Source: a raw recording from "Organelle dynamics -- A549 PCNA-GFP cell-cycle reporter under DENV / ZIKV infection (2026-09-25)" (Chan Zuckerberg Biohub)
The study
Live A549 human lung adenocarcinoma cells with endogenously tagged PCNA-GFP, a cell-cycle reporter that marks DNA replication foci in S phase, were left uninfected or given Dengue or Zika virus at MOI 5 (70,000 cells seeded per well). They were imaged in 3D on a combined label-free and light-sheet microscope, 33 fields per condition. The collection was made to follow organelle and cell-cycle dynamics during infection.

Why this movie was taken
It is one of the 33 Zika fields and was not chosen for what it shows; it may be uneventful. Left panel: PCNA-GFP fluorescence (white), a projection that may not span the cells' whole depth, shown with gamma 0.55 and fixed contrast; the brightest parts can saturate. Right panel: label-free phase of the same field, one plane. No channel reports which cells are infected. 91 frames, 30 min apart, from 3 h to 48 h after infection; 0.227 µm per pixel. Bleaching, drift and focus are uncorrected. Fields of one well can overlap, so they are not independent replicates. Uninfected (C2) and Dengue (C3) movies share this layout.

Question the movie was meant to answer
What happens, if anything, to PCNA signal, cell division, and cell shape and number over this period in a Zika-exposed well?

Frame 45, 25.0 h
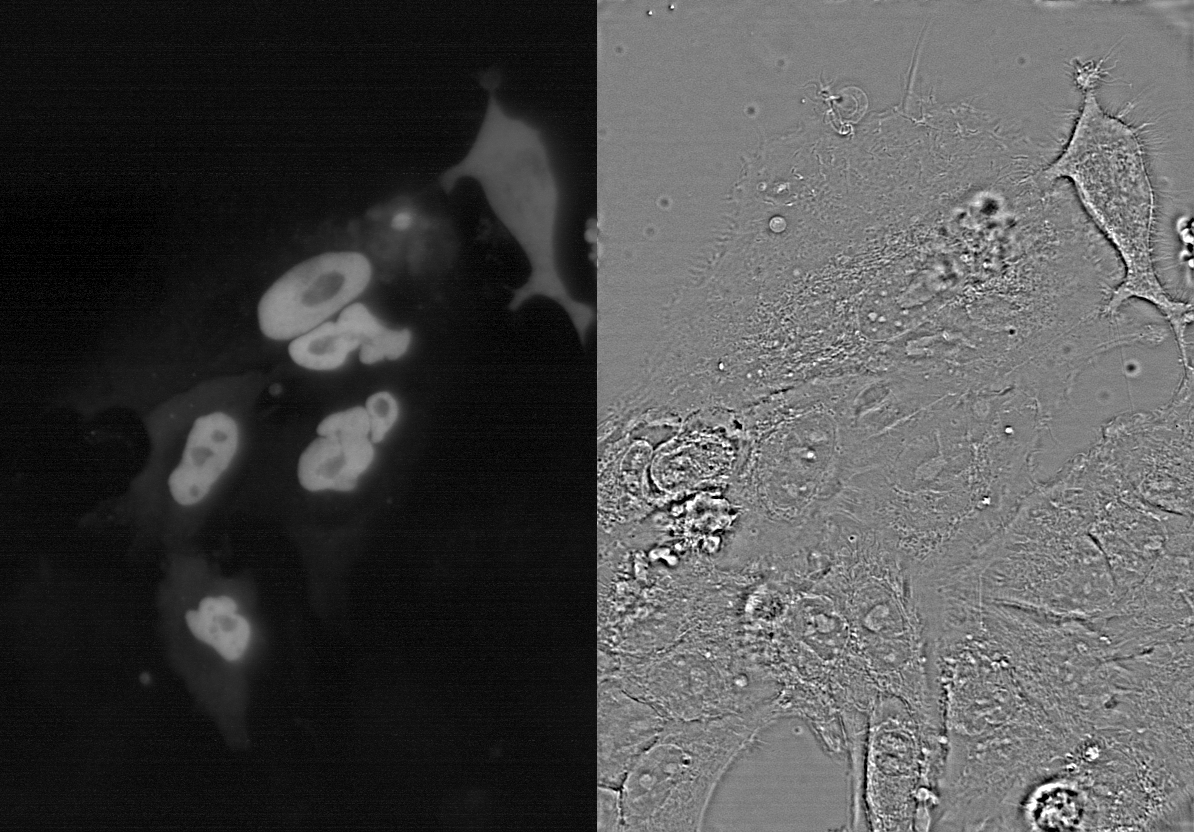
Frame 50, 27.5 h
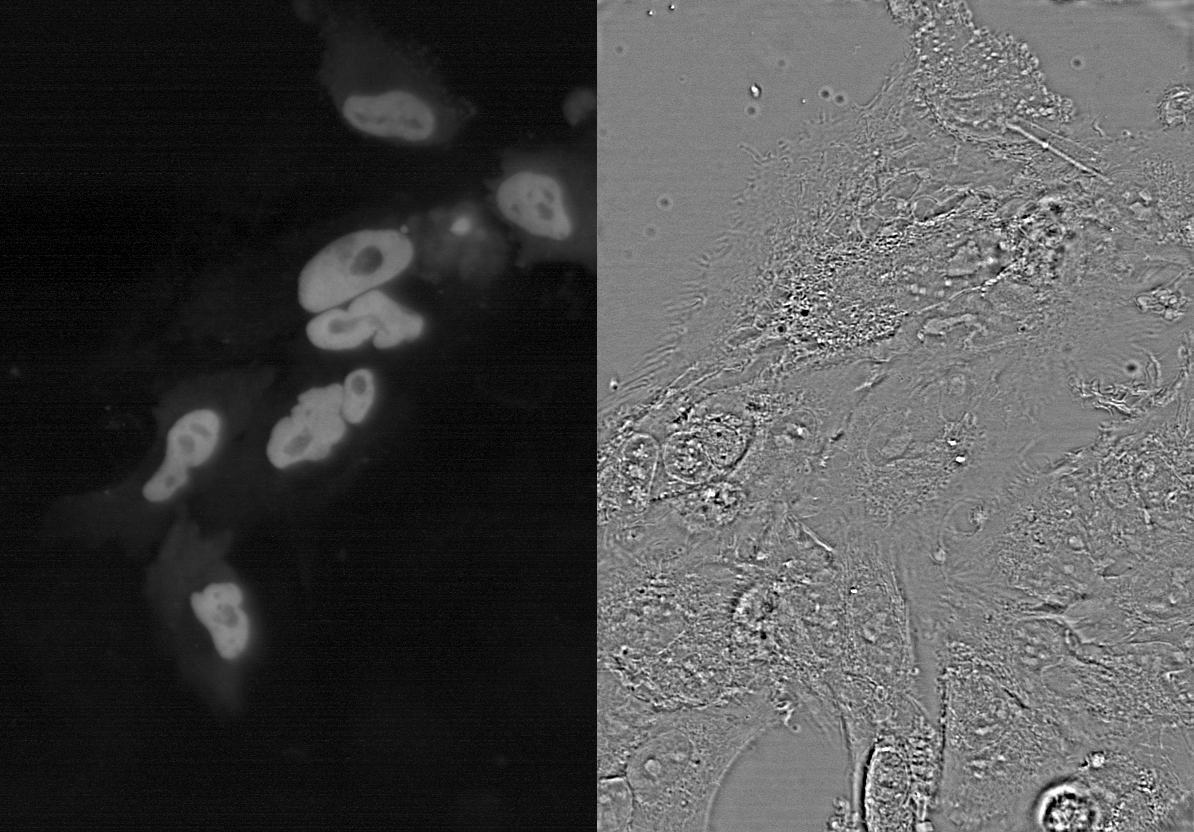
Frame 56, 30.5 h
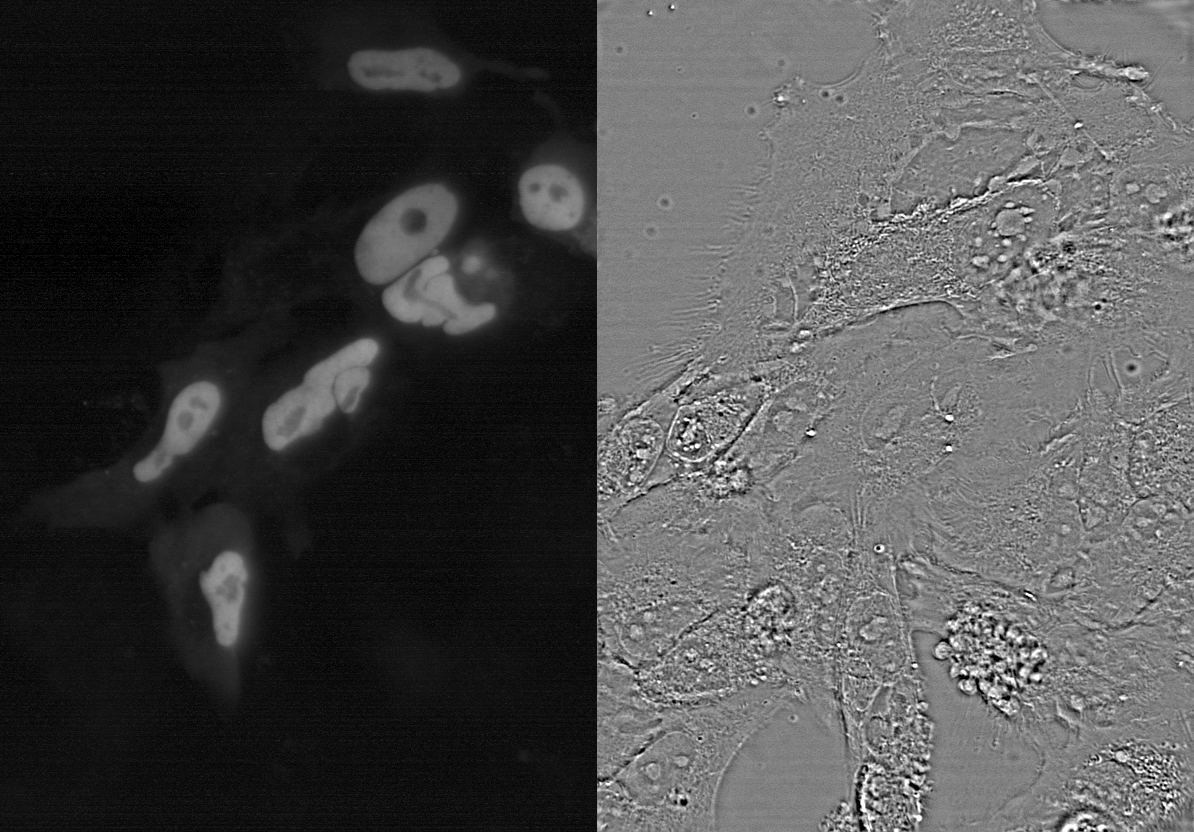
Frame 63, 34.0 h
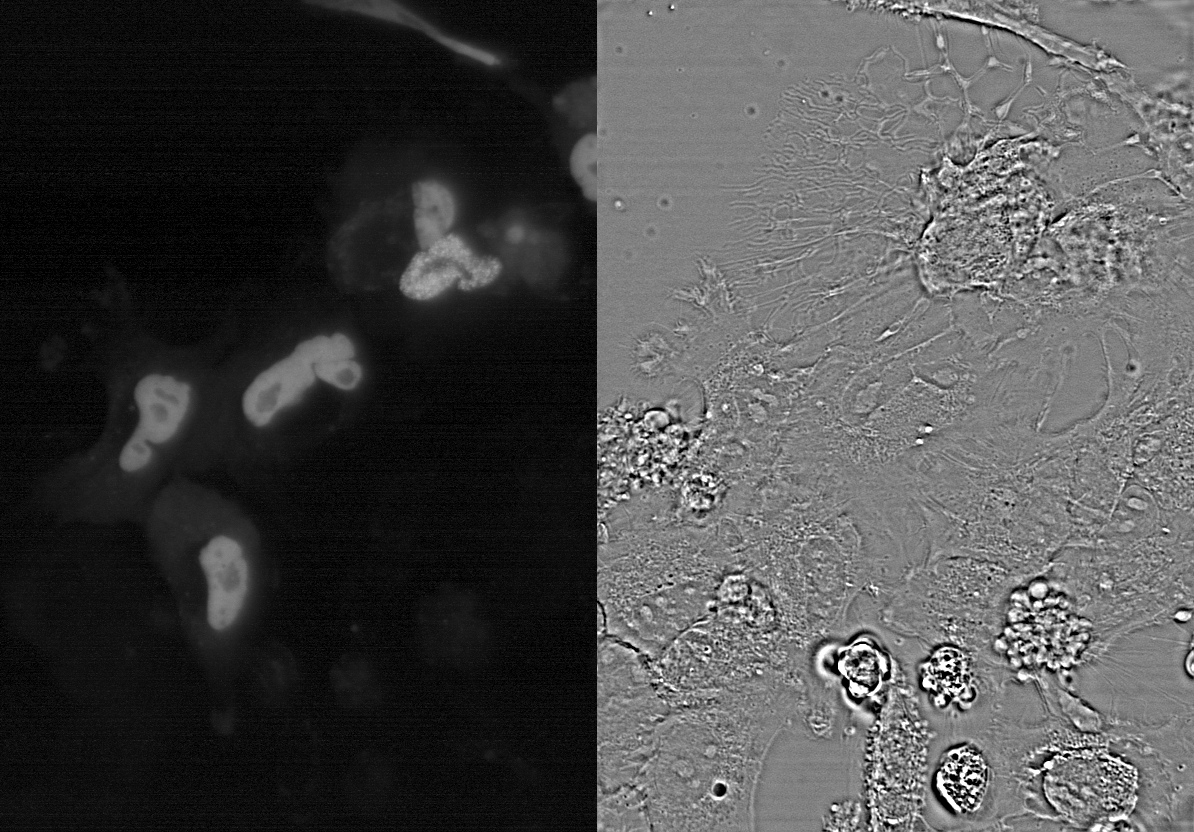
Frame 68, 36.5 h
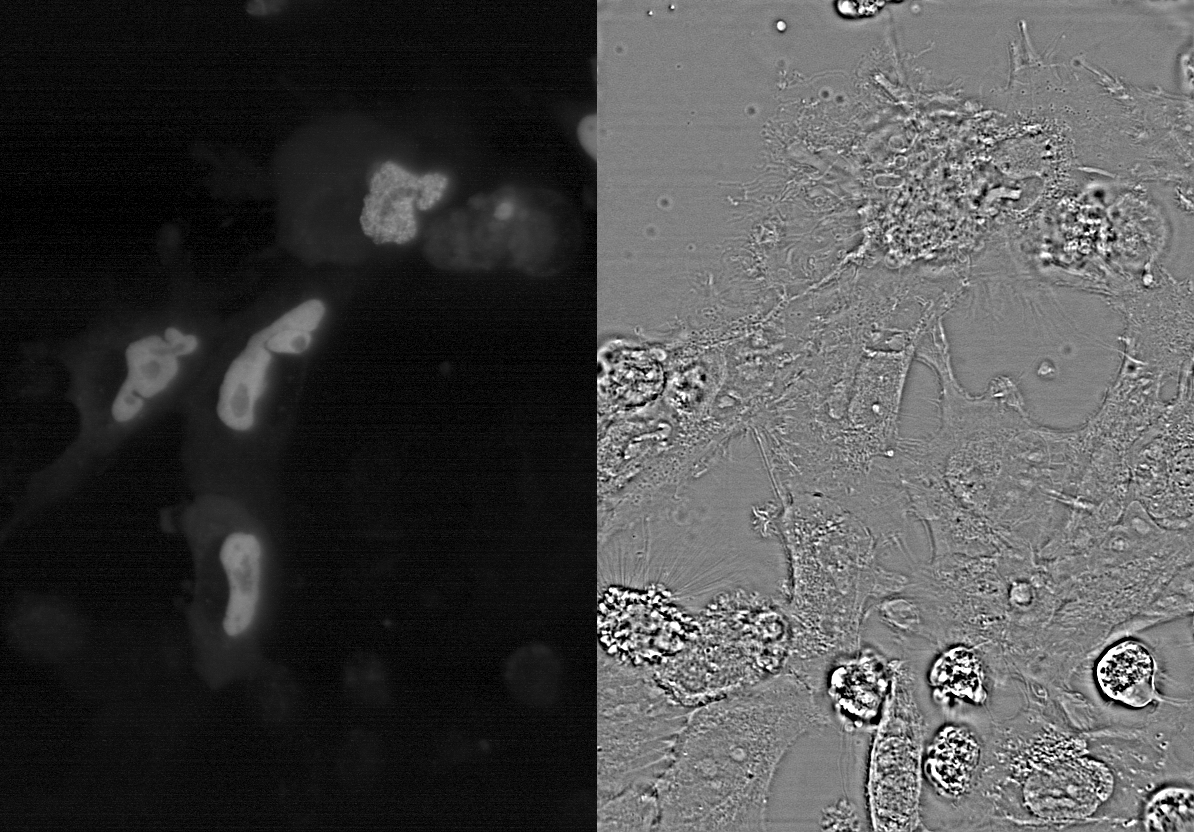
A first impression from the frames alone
A corpse judged ruptured at 24 h still holds PCNA and shows swollen lobes again from about 34 h to 48 h. Seen: the large PCNA-filled balloons vanish at 24.0 h, leaving a dim foamy halo and a small PCNA spot. In phase the corpse becomes a vesicle-like patch within the layer of living cells. From about 34-37.5 h, as the overlying or adjacent spread cell contracts, the corpse has rounded lobes filled with dilute PCNA again, and these persist to 48.0 h; its bright spot is visible until at least 44 h. Inference: a freely ruptured corpse should lose soluble PCNA within minutes, so my earlier reading of secondary necrosis at 24 h is probably wrong or only partial (one balloon lost). The corpse may have been flattened or covered, or engulfed and then released when its host collapsed. That would be about 33 h of protein retention after the first collapse. PCNA cross-linked into insoluble debris, or material from the newly dying cell, are alternatives.

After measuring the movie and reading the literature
Burst corpse kept PCNA; re-swelling largely nuclei uncovering it
In one dead cell, a fluid-filled bubble lost its PCNA in one step at about 24 hours while the rest of the corpse kept a PCNA signal to 48 hours, and its apparent re-swelling at 34 hours is largely the corpse coming out from behind two bright living nuclei, with a small change of its own.

Two needed tests cannot be run: no dye reports membrane rupture, and no z-stack shows whether the corpse lies on, under or inside a living cell. Everything below concerns one corpse.

Seen. The first PCNA-positive cell to die collapses at 15-15.5 h and by 18 h has clear PCNA-filled balloons round a granular body with a bright spot. The right balloon dims slowly to 23.5 h, then loses about 71% of its signal in one frame; a faint disc is left for that frame and the phase ring is gone. Spot and granular body do not drop. About 30% of visible corpse PCNA goes in that step. The remnant stays visible to 48 h. This supports the reader's view that the rupture was partial and that one balloon was lost.

The second swelling is largely, but not wholly, a matter of visibility. From about 25 h two spread cells bring bright nuclei across the corpse, and granular phase texture is visible through the lobed nucleus at 29-33.5 h. Visible signal falls to 208-301 and rises to 449-466 as the nuclei move off by 36-38 h, against 346-431 just after the burst and 613 before it. Measured against my reading, a mostly exposed right-hand sector also gains about 24% and its edge moves outward in some directions, so some rounding, rotation or change of height is real. One earlier series in its favour, a disc at 29-33.5 h, lay too close to a nucleus and is withdrawn.

The projection matters. Masking by bright nuclei is itself a product of projecting the stack and of fixed display contrast, and a projection that misses part of the depth could add to the apparent loss or regain. It does not easily explain loss in the balloon alone.

Elsewhere, support is thinner than I first wrote. No second abrupt burst was found in 5 other movies. The one Dengue corpse measured keeps its core PCNA to 48 h, but its balloon dims mainly by swelling. One Zika-field corpse crosses a living nucleus, stays visible in phase while its PCNA is masked, and comes out somewhat dimmer, 132 to about 103. Nothing here ties the behaviour to Zika, and the uninfected field had too few deaths to test it.

The nearest paper opened is PMC5216131: ballooning and leakage of late apoptotic cells. What remains is an example of a PCNA-containing remnant outlasting a partial rupture. Engulfment and release stays possible and untested. The record has no paper.

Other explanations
1. Corpse intact throughout, flattened or moved out of the projection at 24 h, then rounded up (about 12%). For: projection may not span the depth; the right sector does grow by 24% later. Against: balloon alone lost 71%, spot steady, phase ring lost in the same frame, 613 not regained.
2. Engulfed by a neighbour, then released (about 10-15%; could be true together with balloon rupture). For: weak phase contrast and perinuclear position at 25-33 h, lobed nucleus seems wrapped round it, beside a cell-free gap from about 37 h. Against: no phagosome rim seen; one corpse elsewhere crosses a nucleus with the same look. Untested: no z-stack or phagosome marker.
3. Real re-swelling by uptake of fluid (about 7%). For: right lobe edge moves out. Against: density does not fall. Not against it: projection geometry is unknown, so constant density is weak evidence.
4. Material from another dying cell (about 3%). For: upper cell contracts at 34 h. Against: right lobe already present at similar density at 24.5-27.5 h, and the upper cell lies to the left.
5. Bleaching or spliced frames (under 3%): median background 14-17, no repeated frames.

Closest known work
Nearest: PMC5216131 (opened in part): apoptotic cells, including after VSV infection, bleb, balloon and release LDH (DFNA5/GSDME secondary necrosis). Same: ballooning then loss of contents. Different: no PCNA, no day-long follow-up in the passages read. Left as new: only the example, one balloon lost while the rest of the corpse keeps a nuclear protein for a further day.
PMC12401683 (opened in part): NINJ1 governs content release from apoptotic bodies; macrophages, no retention movie read.
PMC6100089 (opened in part): GFP in A549 stays high in apoptosis and falls with membrane perforation; population assay.
PMC7448217 (opened in part): airway epithelial cells engulf apoptotic cells; rival 2 only.
PMC7349056 (opened in part): Zika in A549, apoptosis; context.
PMC6288192 (opened in part): secondary necrosis by DIC; no retention result read.
PMC13761373 (not opened): nuclear bleb rupture, a different structure.

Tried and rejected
A check corpse mask: contaminated by nuclei, discarded. A check mask: frames 53-62 partly covered, 83 and 91 contaminated. A check disc at frames 53-62: too near nuclei, withdrawn. A check texture mask: clipped and includes host texture, trend only. A check sector: frame 50 contaminated by a neighbour; frames 40, 46 and 53-62 partly covered. My first statement that a Dengue balloon was lost like this one is withdrawn: it dims mainly while swelling (centre x radius squared 32k to 22k). My first statement that the C4_0113 corpse emerged unchanged is withdrawn. 'Density must fall if it swells' is weakened because the projection type is unknown.

